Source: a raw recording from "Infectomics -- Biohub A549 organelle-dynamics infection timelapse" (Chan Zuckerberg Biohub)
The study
A collection of live 3D timelapses of A549 human lung adenocarcinoma cells carrying fluorescent reporters, with or without flavivirus, on a light-sheet and label-free microscope. With this marker there are 16 fields of Zika virus at MOI 5 (well B2) and 4 uninfected fields (well A2).

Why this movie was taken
It is one of the Zika fields, recorded as part of the collection and not chosen for what it shows; fields of one well may overlap. Left panel: green, SEC61B (endoplasmic reticulum); magenta, pAL17 (viral infection reporter). The archive labels the well G3BP1; SEC61B is inferred from the plate name and signal pattern. From general knowledge, not the record, such sensors are anchored in the endoplasmic reticulum and move into the nucleus when the viral protease cuts them. Right panel: label-free phase, one plane, same field. 67 frames, 30 min apart, from 3 to 36 h after infection (archive's clock); 0.227 µm per pixel. Fluorescence is a projection that may not span the whole cell depth, with gamma 0.7 and fixed contrast; bright parts can saturate. Bleaching, drift and focus are uncorrected.

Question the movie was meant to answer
Do the reporter signal, the endoplasmic reticulum marker and cell shape change over time after Zika virus is added, and if so when and in which cells?

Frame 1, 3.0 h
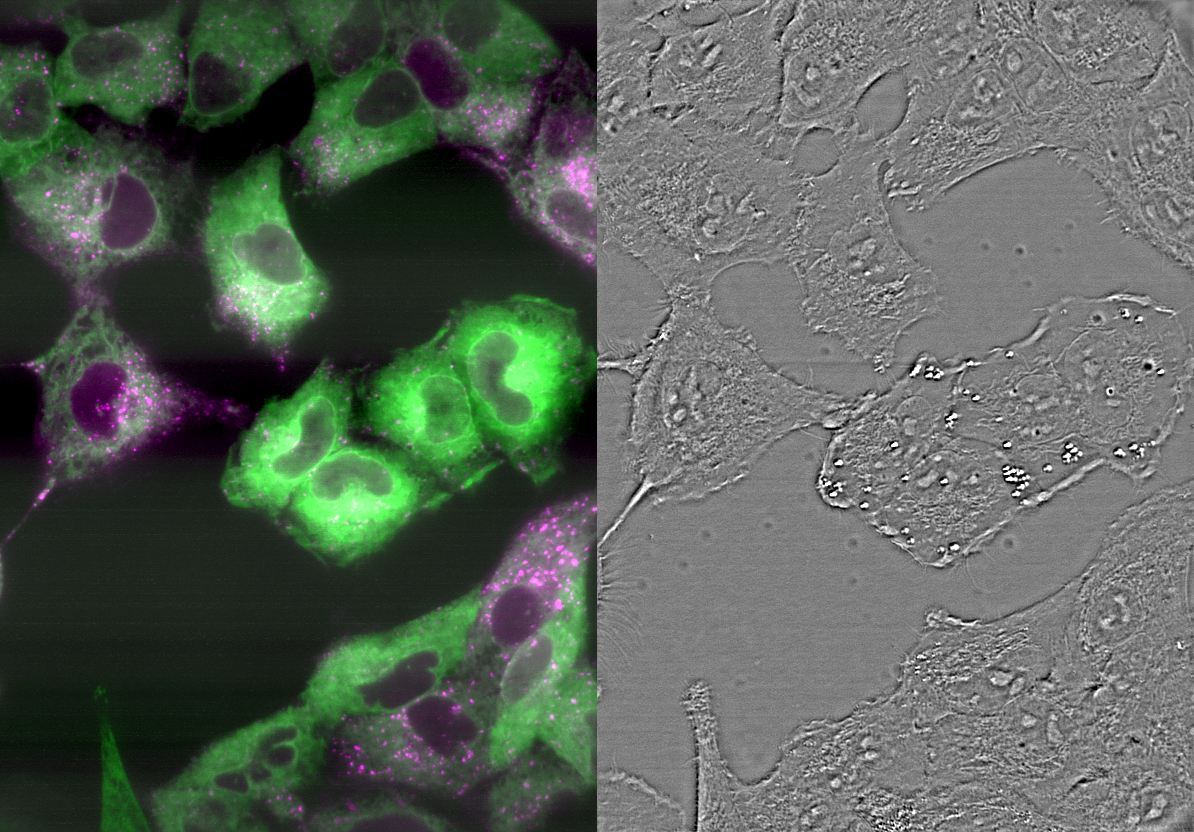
These A549 lung epithelial cells carry two reporters. SEC61B, part of the ER translocon, marks the membrane network that is continuous with the nuclear envelope and where secreted and membrane proteins are made. Zika needs this same membrane: its RNA is translated there as one polyprotein, which the viral NS2B-3 protease helps cut, and in other work the virus folds ER into replication compartments near the nucleus. The pAL17 sensor, if it works like a published ER-anchored Zika sensor (PMC5850402), stays outside the nucleus until that protease releases it, so rising nuclear signal would report viral protein production cell by cell.

At 3 h the cells are well spread in islands, with intact edges, clear nucleoli and no rounding. ER fills the cytoplasm and rims the nuclei, but its level varies widely. Four neighbours are brightest, several with kidney-shaped nuclei cupping dense ER. Uninfected A549 cells of the same collection also have notched nuclei and 3 h is early, so this shape probably predates infection. Refractile granules, possibly lipid droplets, lie mostly near these cells' margins.

pAL17 spreads diffusely through the perinuclear, ER-rich cytoplasm, as uncut sensor should, including in the ER-rich four; puncta on top of it may be endosomes, lysosomes or aggregates. Several nuclei already hold dim, diffuse signal, probably baseline leakage, so infection must be judged by each cell's change from this start.

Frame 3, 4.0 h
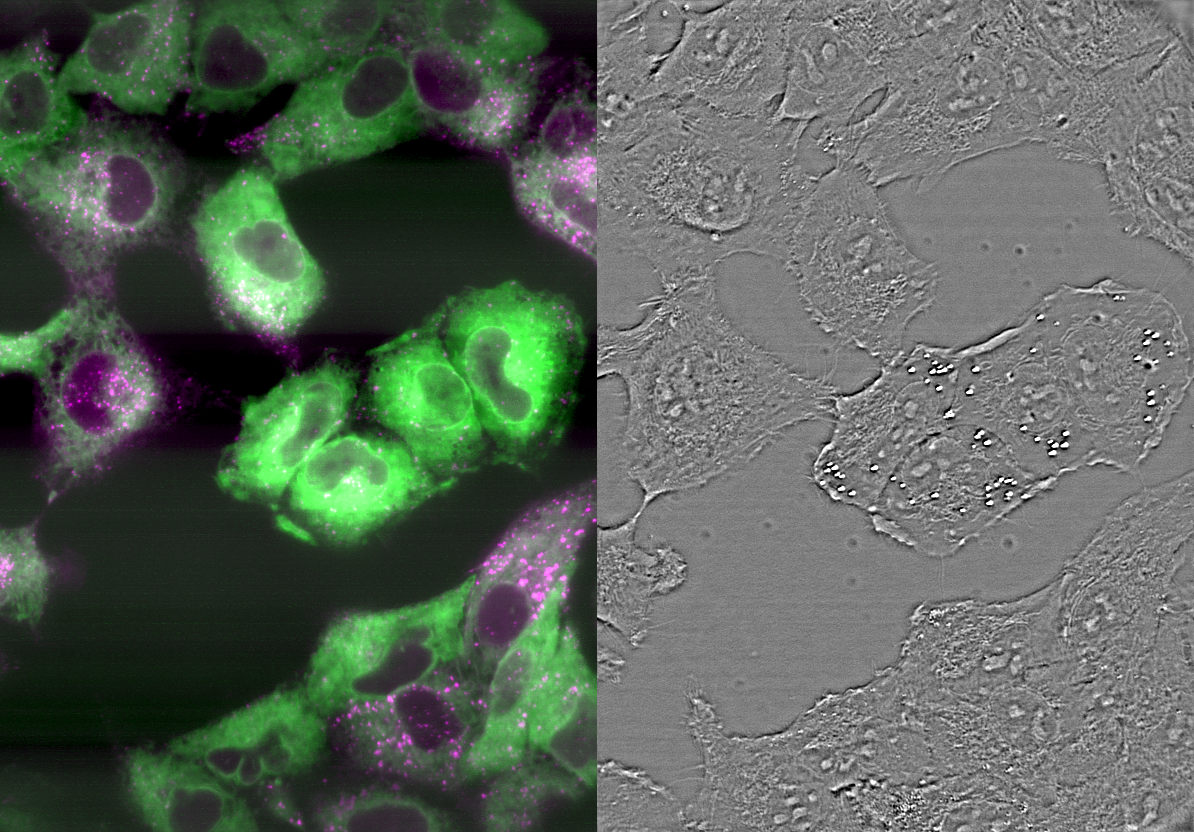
The cells are still behaving like healthy migrating epithelium, with no convincing sign of viral protein production yet. The reticulated cell beside the bright cluster pulls in its long trailing process by 3.5 h, and by 4 h a neighbour has moved in below it. The small gaps in the upper island narrow as cells spread into them, and the thin spike beside the lower island withdraws. These shifts probably reflect ordinary actin-driven protrusion and retraction.

In the four ER-rich cells, granules that sat partly in clumps near the margins become more dispersed, as organelles carried along microtubules would. Their kidney-shaped nuclei and dense ER stay much the same, supporting a pre-existing state. The bright strip at one cell's edge is probably a thick ruffle rather than newly made ER.

pAL17 puncta reshuffle, including some over the reticulated cell's nucleus, where they may lie above or below it. Diffuse nuclear signal does not clearly rise in any cell, so none shows detectable protease release.

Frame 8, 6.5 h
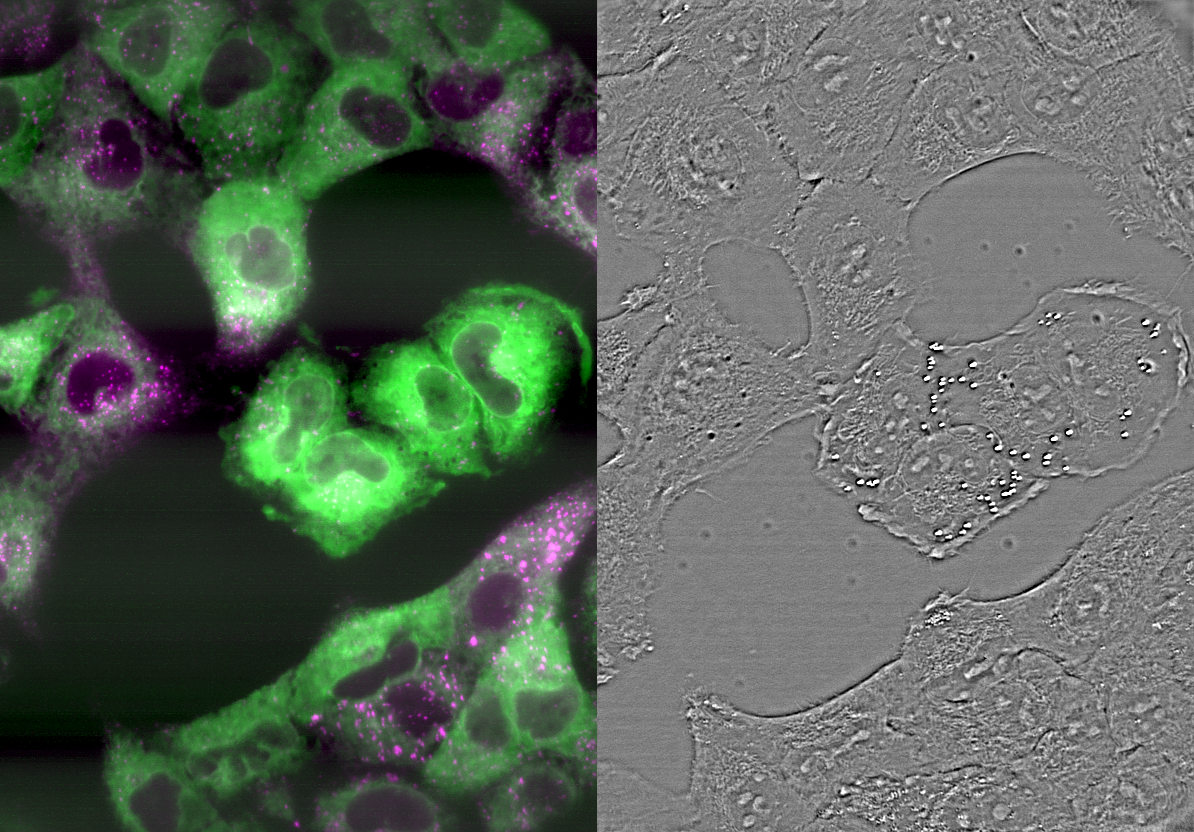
The islands are knitting together while individual nuclei change shape, and there is still no clear sign of viral protease activity. A cell from the upper island crawls down and meets the ER-rich cell below it by about 5.5 h. The reticulated cell spreads toward the neighbour below it, closing most of that gap. The remaining open edges become smooth arcs, probably held under tension by actin cables between cells. Membrane still ruffles along the outer edge of the ER-rich cluster.

The nucleus of the upper reticulated cell goes from oval to pinched by 4.5 h and stays lobed. The reticulated cell below it ends with a dent filled by puncta and ER, suggesting cytoskeletal or perinuclear organelle pressure. Early viral remodelling cannot be excluded, but the ER shows no matching new compaction.

Refractile granules in the cluster keep moving, many now lining cell borders, so they are actively transported. pAL17 shows no sustained nuclear rise; darker-looking nuclei partly reflect less ER overlying them.

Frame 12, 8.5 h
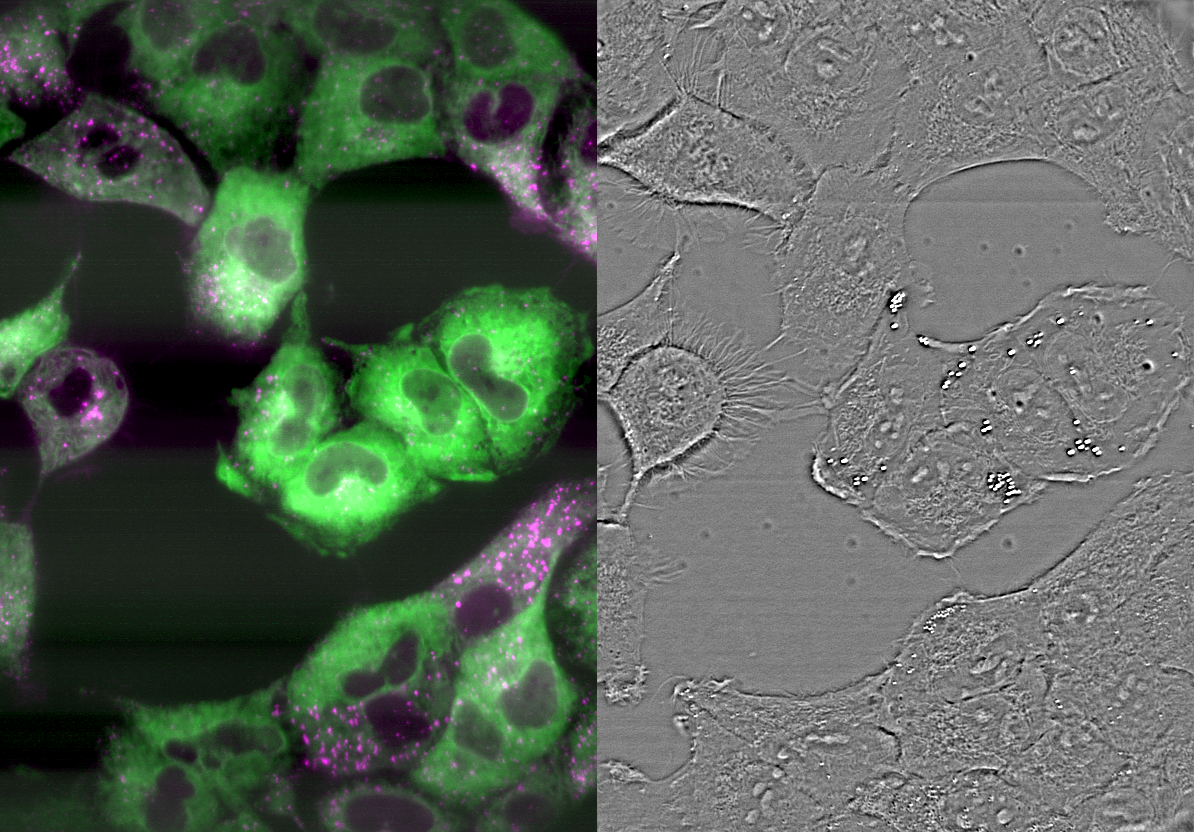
Two neighbouring cells lose their spread shape together and are most likely entering mitosis; both have low SEC61B and nuclear pAL17 from the start. The lower one still bridges to its neighbours at 7.5 h, contracts to an angular body by 8.0 h and is nearly round by 8.5 h, with a halo of retraction fibres tethered to the substrate. The upper cell's nucleus creases by 8.0 h while the cell is still spread; by 8.5 h its cytoplasm has pulled in too. This undoes the earlier knitting together on that side.

In both cells the diffuse pAL17 that had filled the nucleus is gone by 8.5 h, leaving a dark space that SEC61B does not enter, while cytoplasmic puncta remain. Breakdown of the envelope would spill the nuclear pool into the cytoplasm, and mitotic chromosomes exclude ER, so this fits prophase to prometaphase better than simple retraction of a sick cell. Without a chromatin label, early cytopathic effect, stress or light damage cannot be ruled out. The signal falls rather than rises, so protease release is not supported.

The ER-rich cluster stays spread. One member extends a process toward the cell above, and its granules clump, some near that process.

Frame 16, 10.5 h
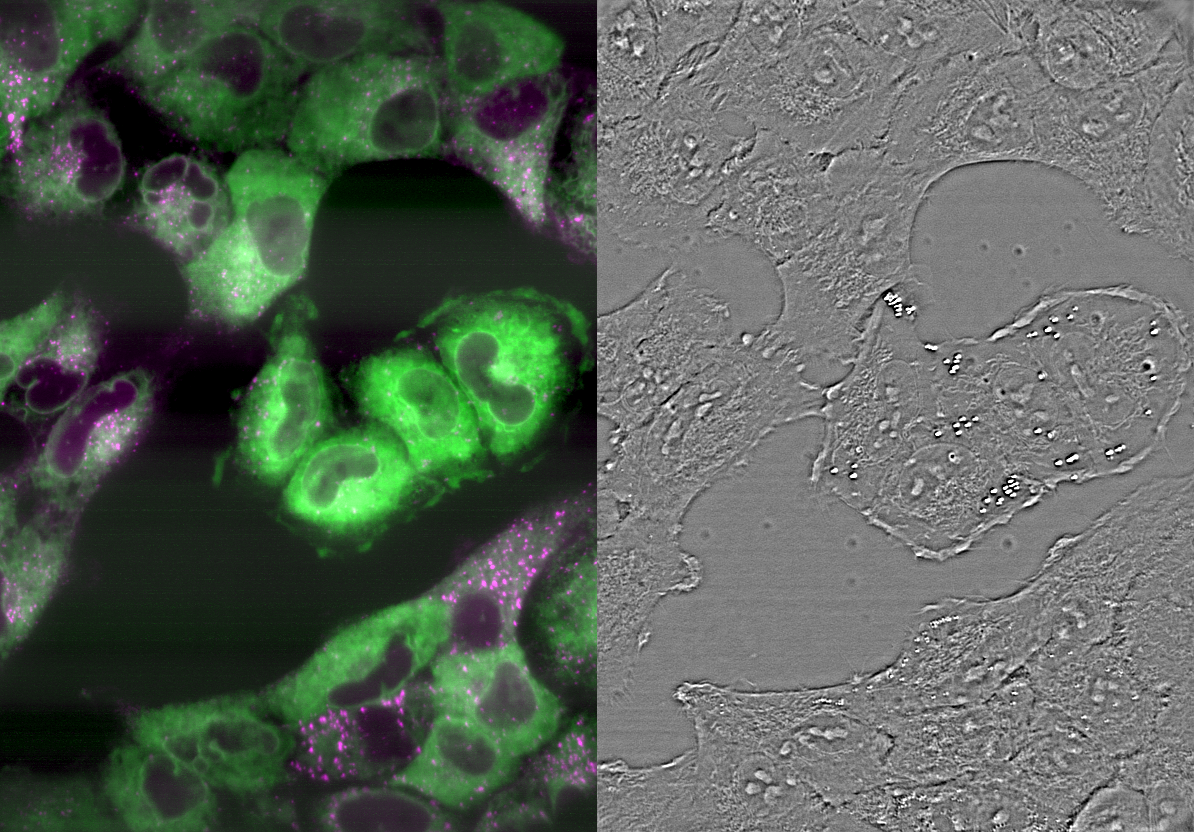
The two rounded cells complete division: each is replaced by a low-SEC61B pair. The lower cell, round at 8.5 h, is two adjacent cells by 9.0 h; the upper one is compact and refractile at 9.0 h and a pair by 9.5 h. Their retraction fibres were probably the anchors that guide respreading, and by 10.5 h the lower pair is flat and has helped close the gap toward the ER-rich cluster.

The daughters' nuclei start small and lobed, then enlarge, rimmed by ER, as envelopes reassemble. pAL17 puncta gather beside them, probably around the centrosome. One upper daughter keeps several nuclear lobes, from incomplete fusion of chromosome groups or a segregation error; a viral cause is not shown.

Diffuse pAL17 reappears in the new nuclei, as expected from reimport of the mother's nuclear pool, so it is not evidence of protease. No undivided cell shows a clear rise, and the ER-rich cluster remains spread.

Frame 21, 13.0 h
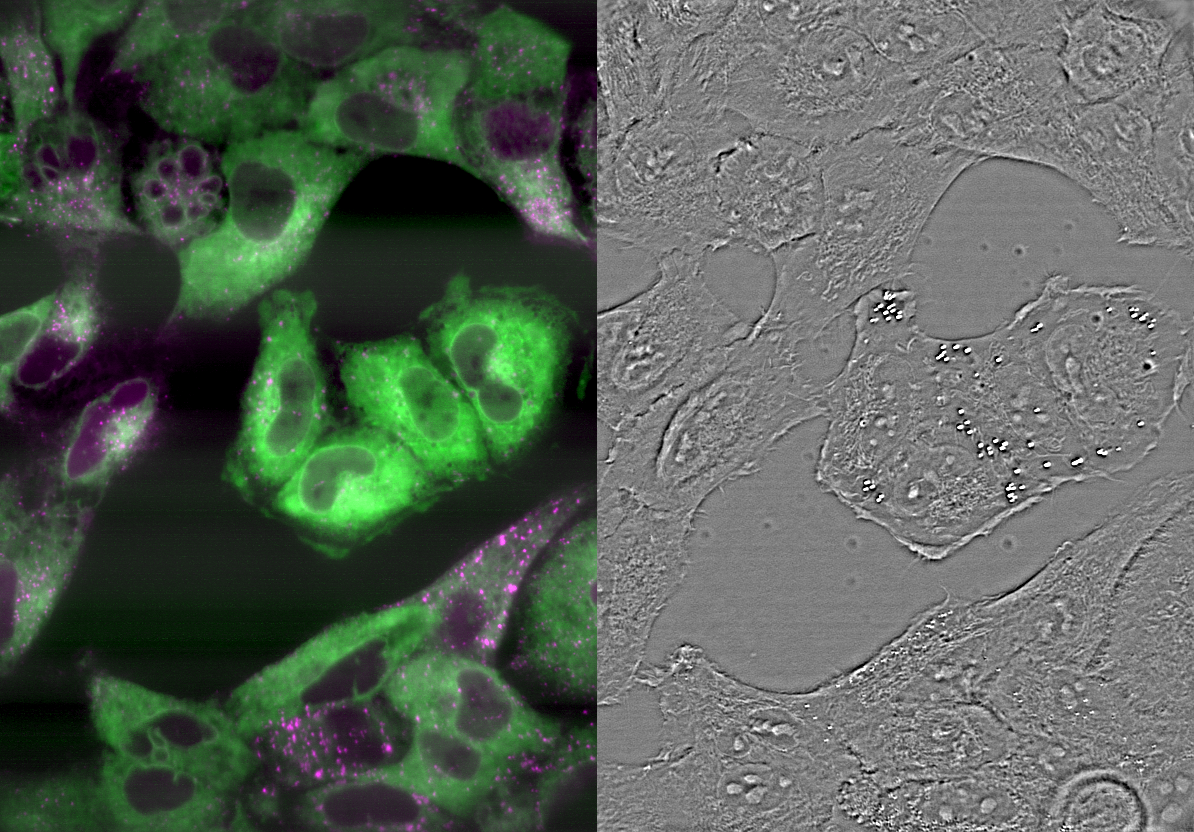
Both daughters of the upper division now have deeply divided nuclei, which makes a defect fixed at mitotic exit less likely to be the whole story. One daughter's few large lobes become a rosette of small ones by 13 h, around a centre packed with ER and pAL17 puncta. Its sister had a largely smooth, kidney-shaped nucleus at 10.5 h, then splits into apparent lobes from 11 h. Microtubule forces around the centrosome, acting on a soft envelope, could pull these folds inward. A segregation error may still contribute, and Zika remodelling of perinuclear membranes is possible but unproven; uninfected A549 fields also hold nuclei with two or three lobes, so lobing alone is no infection sign. The apparent lobe count also changes as the nucleus turns.

Elsewhere the epithelium stays motile: lamellae from the low-SEC61B cells reach the upper island by about 12 h, enclosing a pore that then shrinks. A cell at the lower edge rounds up by about 12.5 h, probably for mitosis. One ER-rich cell broadens its granule-filled process, but the cluster's kidney-shaped nuclei persist. pAL17 shows no sustained nuclear rise, so protease release remains undetected.

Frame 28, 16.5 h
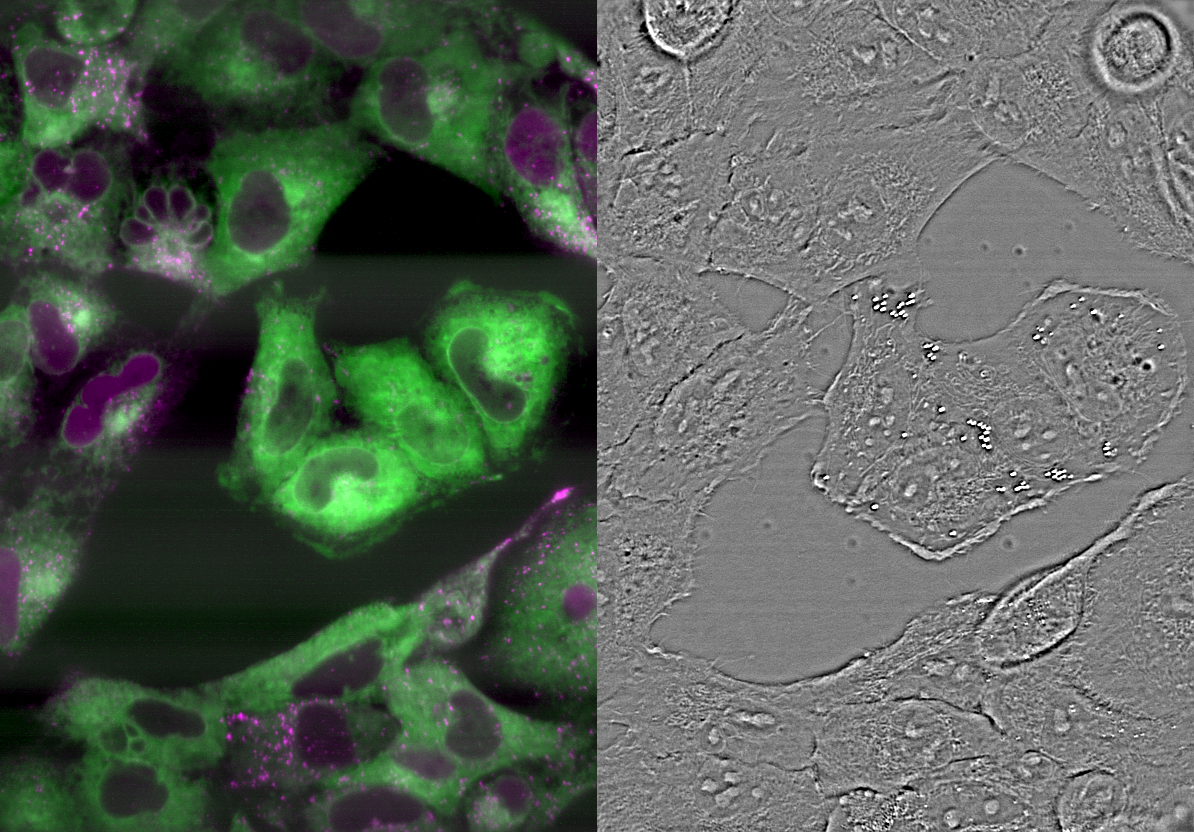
The first sustained nuclear rise of pAL17 now appears, the best candidate so far for viral protease release. The nuclei of the left-edge cell and the upper-right cell gain roughly a third between 13 to 14 h and 16.5 h, with a smaller gain in the broad cell at the right edge. The lower division pair has not clearly joined: its elongated nucleus stays at the level it recovered after mitosis, and its partner gains only slightly. ER-rich cluster nuclei stay dark and the lobed pair changes little, arguing against a field-wide shift. Beside the partner nucleus SEC61B has condensed into a compact patch since about 14 h, before that nucleus clearly brightens. In A549 cells Zika replication vesicles and altered ER can gather on one side of the nucleus at the microtubule-organizing centre (PMC13288479), but ordinary centrosomal ER crowding could look alike.

The rosette opens into a fan around ER and puncta gathered on one side, and its sister's lobes become fewer and broader, supporting reversible cytoskeletal folding.

Cell division continues: the rounded lower-edge cell is apparently two by 15.5 h and flat by 16.5 h. A puncta-rich lower-island cell retracts abruptly by 16.5 h, leaving a sensor-tipped process, and a top-edge cell rounds at the same time; both may be entering mitosis. The upper-right cell rounded since 14 h has not visibly divided, so mitotic delay or injury is possible.

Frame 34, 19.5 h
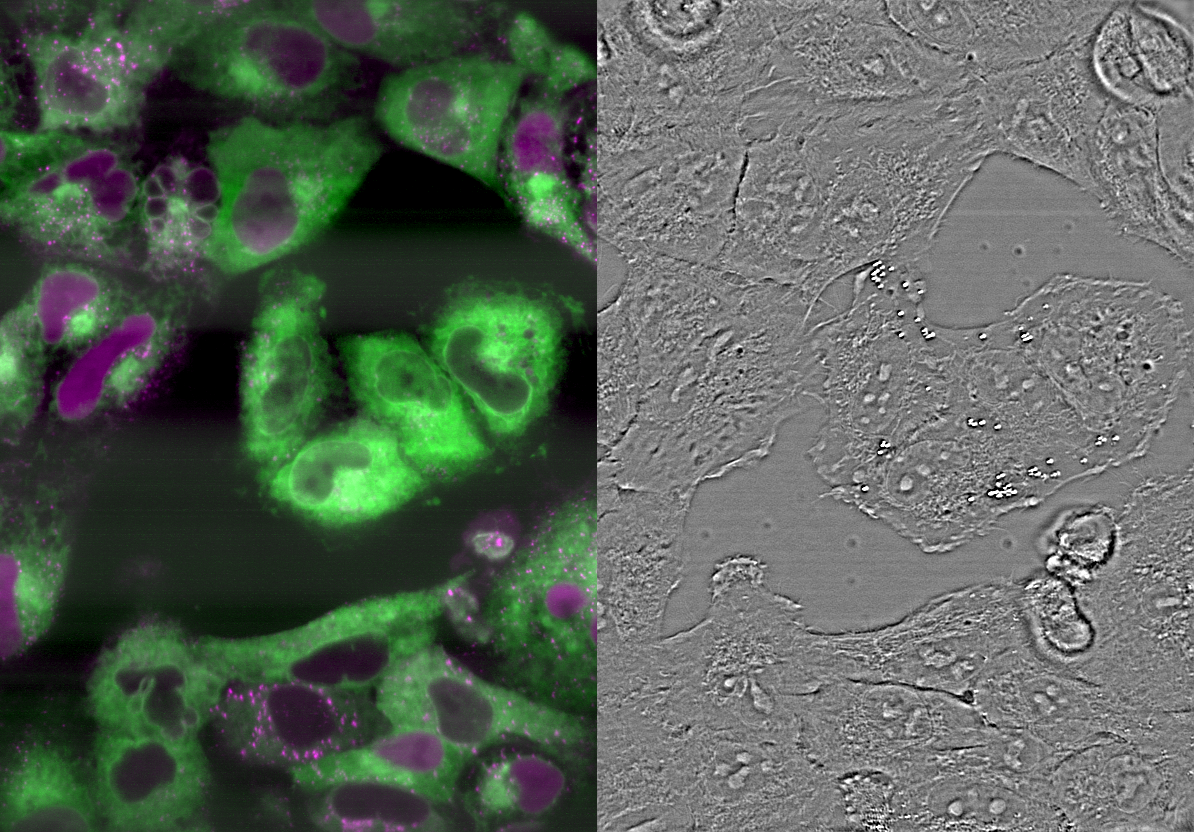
Probable protease release is spreading cell by cell. Nuclear pAL17 climbs in the elongated nucleus from about 17.5 h and nearly doubles in its division partner by 19 h; the upper-right cell, the left-edge cell and several lower-island cells gain too, and the rosette's lobed sister begins to. In the SEC61B-rich cell above the cluster the nucleus now matches a cytoplasm that has faded, as relocation of the sensor would produce. The ER-rich cluster and the puncta-rich lower cell lack a matching rise, and uninfected cells keep nuclei darker than their cytoplasm, so a uniform brightness change is unlikely. Compact ER sits beside some brightening nuclei but also beside nuclei that are still dim, such as the rosette, so it may precede the reporter or arise independently.

The retracting lower-island cell was entering mitosis: it is round by 17 to 18 h and becomes two bodies by 19.5 h, with bleb-like material between them. The upper-right cell, rounded since 14 h, looks paired from about 18 h, favouring slow division over injury. Both stayed round longer than the earlier dividers, possibly from viral or imaging stress. The top-edge cell is still round.

The fan-shaped nucleus closes back into a rosette around ER and puncta, further supporting reversible folding. Lower-island lamellae advance and narrow the gap.

